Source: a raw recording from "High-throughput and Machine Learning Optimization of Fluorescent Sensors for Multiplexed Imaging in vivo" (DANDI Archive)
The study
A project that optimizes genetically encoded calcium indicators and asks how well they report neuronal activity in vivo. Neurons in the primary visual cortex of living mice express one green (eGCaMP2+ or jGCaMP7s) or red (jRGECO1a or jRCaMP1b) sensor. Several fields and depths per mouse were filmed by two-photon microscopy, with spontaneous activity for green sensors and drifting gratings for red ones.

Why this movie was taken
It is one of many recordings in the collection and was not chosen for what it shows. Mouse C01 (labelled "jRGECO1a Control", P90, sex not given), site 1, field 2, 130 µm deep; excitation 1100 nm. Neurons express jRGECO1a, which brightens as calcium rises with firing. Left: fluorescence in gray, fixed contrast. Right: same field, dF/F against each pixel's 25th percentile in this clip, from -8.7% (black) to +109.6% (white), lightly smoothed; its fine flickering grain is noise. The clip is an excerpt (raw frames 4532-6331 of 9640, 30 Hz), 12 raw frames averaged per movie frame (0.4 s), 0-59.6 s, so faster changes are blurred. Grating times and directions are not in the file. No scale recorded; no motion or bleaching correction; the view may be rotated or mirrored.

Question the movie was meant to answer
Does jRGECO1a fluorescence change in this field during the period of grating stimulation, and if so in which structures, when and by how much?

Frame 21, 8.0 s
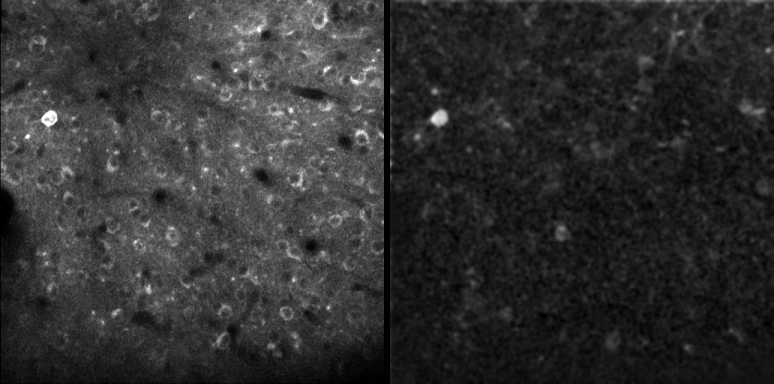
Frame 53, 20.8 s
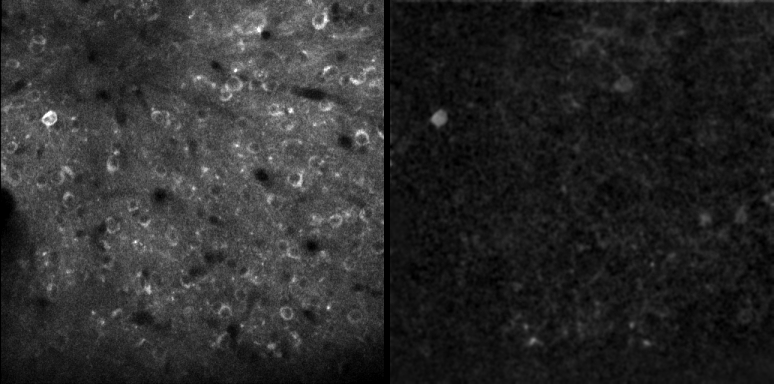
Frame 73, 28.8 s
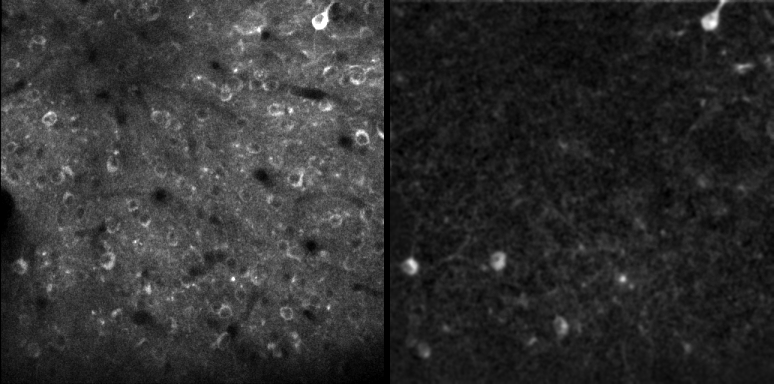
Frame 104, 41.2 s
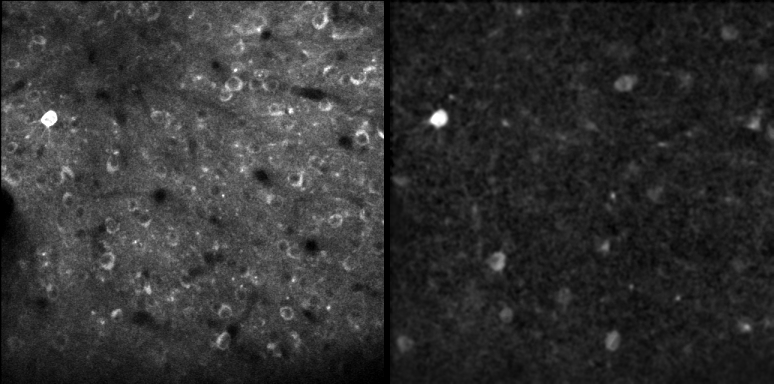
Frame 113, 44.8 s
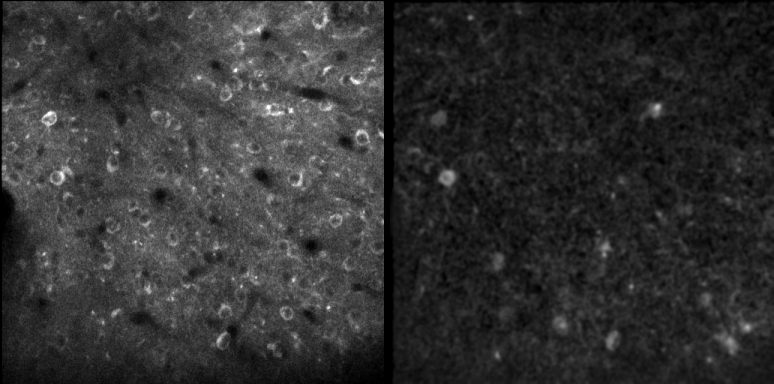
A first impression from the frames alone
A neurite beside the right-edge soma and the soma itself light up independently. At 22.0, 23.6 and 25.2 s the oblique process and its bright spot are raised while the adjacent soma shows no comparable ring. At 11.6, 50.8 and 56.0 s the soma is very bright and the spot is not visible. At 47.6 and 54.4 s both are bright, and at 54.4 s the process seems to join the soma. If it is that cell's dendrite, calcium entered one branch for about 3 s without somatic firing, and back-propagation into it failed or cleared early in other bursts. A branch-local spike or synaptic plateau would fit. A neurite of another neuron passing the soma is the simplest alternative.

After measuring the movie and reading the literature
Independent flashes probably come from a passing fibre
A thin nerve fibre beside a cell body at the picture's edge lit up without that cell in one of its three episodes and stayed dark in three of the cell's bursts; it probably passes the cell and belongs to another neuron, but the stretch nearest the cell is too dim to prove this.

What could not be settled comes first. Whether the process joins this soma needs a z-stack, and the test available here, following it column by column past the soma, did not resolve the stretch beside the soma above noise. The parent cell is therefore inferred.

The observation itself holds, for one pair in one clip. In 1 of 3 neurite episodes (22.0-26.0 s) the spot rose by 24-72% with its shaft while the soma stayed near baseline. In 3 soma bursts, near 11.6, 50.8 and 56.0 s, the spot averaged 2%, within noise. Two episodes, near 47 and 54 s, involved both. Lateral motion was under half a pixel and the raw fluorescence shows the same events.

Why I favour a passing neurite: beyond the soma's upper-left shoulder, in line with the shaft, a thin line reaches the field border about six pixels above the soma's rim. It was raised above every baseline window in all three parts of the neurite-only episode and at 54 s by both contrasts used, and at 47 s by only one. It follows the spot (r = 0.57 and 0.54), also after neuropil is removed (0.50 and 0.56) and, more weakly, with that episode left out (0.39 and 0.45). The soma has a different thin process, raised in 3 of 3 soma-only bursts and in none of the three neurite-only parts. The shaft-to-spot ratio is unchanged when the soma is active.

Against this reading: the line is dim; columns 369-377 are within noise; the raw contrast also follows the soma weakly (r = 0.23, P = 0.033), possibly from glow; and a first box measurement found no link to the spot. Attached processes elsewhere rarely fired without their somas (1 of 9 did, for 2 frames), but several were below threshold in most somatic-event frames. A dark branch during a burst is therefore weak evidence of anything.

I put a passing neurite at about 78%, two separate structures at 12%, and the edge cell's own branch-local calcium at 8%. Projection of one optical plane can produce the contact seen at 54.4 s; frame averaging cannot produce the one-sided episode.

The record says nothing about this and no paper of the dataset was found. The nearest opened paper, PMC8815790, already describes transients beside a soma that come from a neighbouring dendrite or axon. Kerlin et al. found almost no independent activity in connected L2/3 dendrites. What remains is one ordinary example; the branch-local interpretation is not supported.

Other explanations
1. The edge cell's own dendrite with branch-local calcium (spike or synaptic plateau): about 8%. For: the resolved shaft ends near the soma's shoulder, contact at 54.4 s, a 4.4 s event. Against: a co-active line continues beyond the soma in the same direction; the soma's own visible process behaves oppositely; almost no independent activity was found in traced L2/3 dendrites. Silence during soma bursts is weak evidence either way: at control processes most soma-event frames were below dendrite threshold in C (11 of 13), D (14 of 16) and o3 d (10 of 11).

2. Two co-active structures: the shaft ends near the soma and a separate neurite lies beyond it. About 12%. The gap at columns 369-377 allows this. It leaves the parent cell open.

3. Motion, focus or display artefact: about 2%. Lateral motion is under 0.5 px and raw fluorescence shows the events; axial motion is untested.

4. Axon versus dendrite: untested. The Y shape at frame 63 suggests a dendritic branch point by eye only.

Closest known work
Nearest: PMC8815790 (TUnCaT; opened at passages). It shows transients in a neuron's trace that come from a dendrite, axon or neighbour, recognised by a spatial profile that does not match the cell. Same: an independently active process beside a soma. Differs: trace unmixing, other sensors and data. Left as new: only this one example, with jRGECO1a.

PMC6821494 (opened at passages): soma and connected L2/3 dendrite imaged together in motor cortex; almost no independent activity in L2/3 dendrites. Differs: connection was established.

PMC8979587 (opened at passages): back-propagating spikes fail to evoke calcium in some L2/3 branches. Differs: patch recordings from identified branches.

PMC6974354 (opened at passages): V1 L5 soma-tuft coupling is high and branch-specific activity rare; mentions regions with overlapping dendrites of other neurons. Differs: layer 5, GCaMP.

PMC6664352 (review; opened at passages): background. PMC11838422 was seen in a search only, not opened.

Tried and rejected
Phase correlation returned exactly zero shift for the field in every frame and was replaced by a least-squares estimate checked with a planted shift. One run failed on an argument. A box ROI on the continuation without flank subtraction gave partial r = 0.00 with the spot; the flank-subtracted contrasts were chosen after that failure and after seeing the averages, so their P values are exploratory. The simple point ROI on the soma's own process failed (r = 0.17, 14 of 14 soma-event frames below threshold, 3 process-alone frames); only the flank-subtracted version follows the soma. In 11 frames with high neuropil and quiet spot, the continuation was 2.2 (dF/F) and -4.4 (raw), so neuropil alone does not raise it consistently. The column-by-column continuity test did not reach significance at columns 369-377. Attached-process controls varied: r from 0.31 to 0.93 over 9 points, chosen by eye. The automatic blob survey (r below 0.3 in 30 of 32 and 68 of 74 pairs) used crude pairing and is not used as evidence. A whole-field correlation map found co-active somata but no connected parent.

Processing: 12-frame averaging could hide onset order and brief events but cannot create a 4.4 s one-sided episode. Single-plane projection can create the apparent contact with the soma. The 60 s excerpt limits the count to 3 neurite episodes. The 25th-percentile baseline affects size, not the presence of the events, which are visible in raw fluorescence.

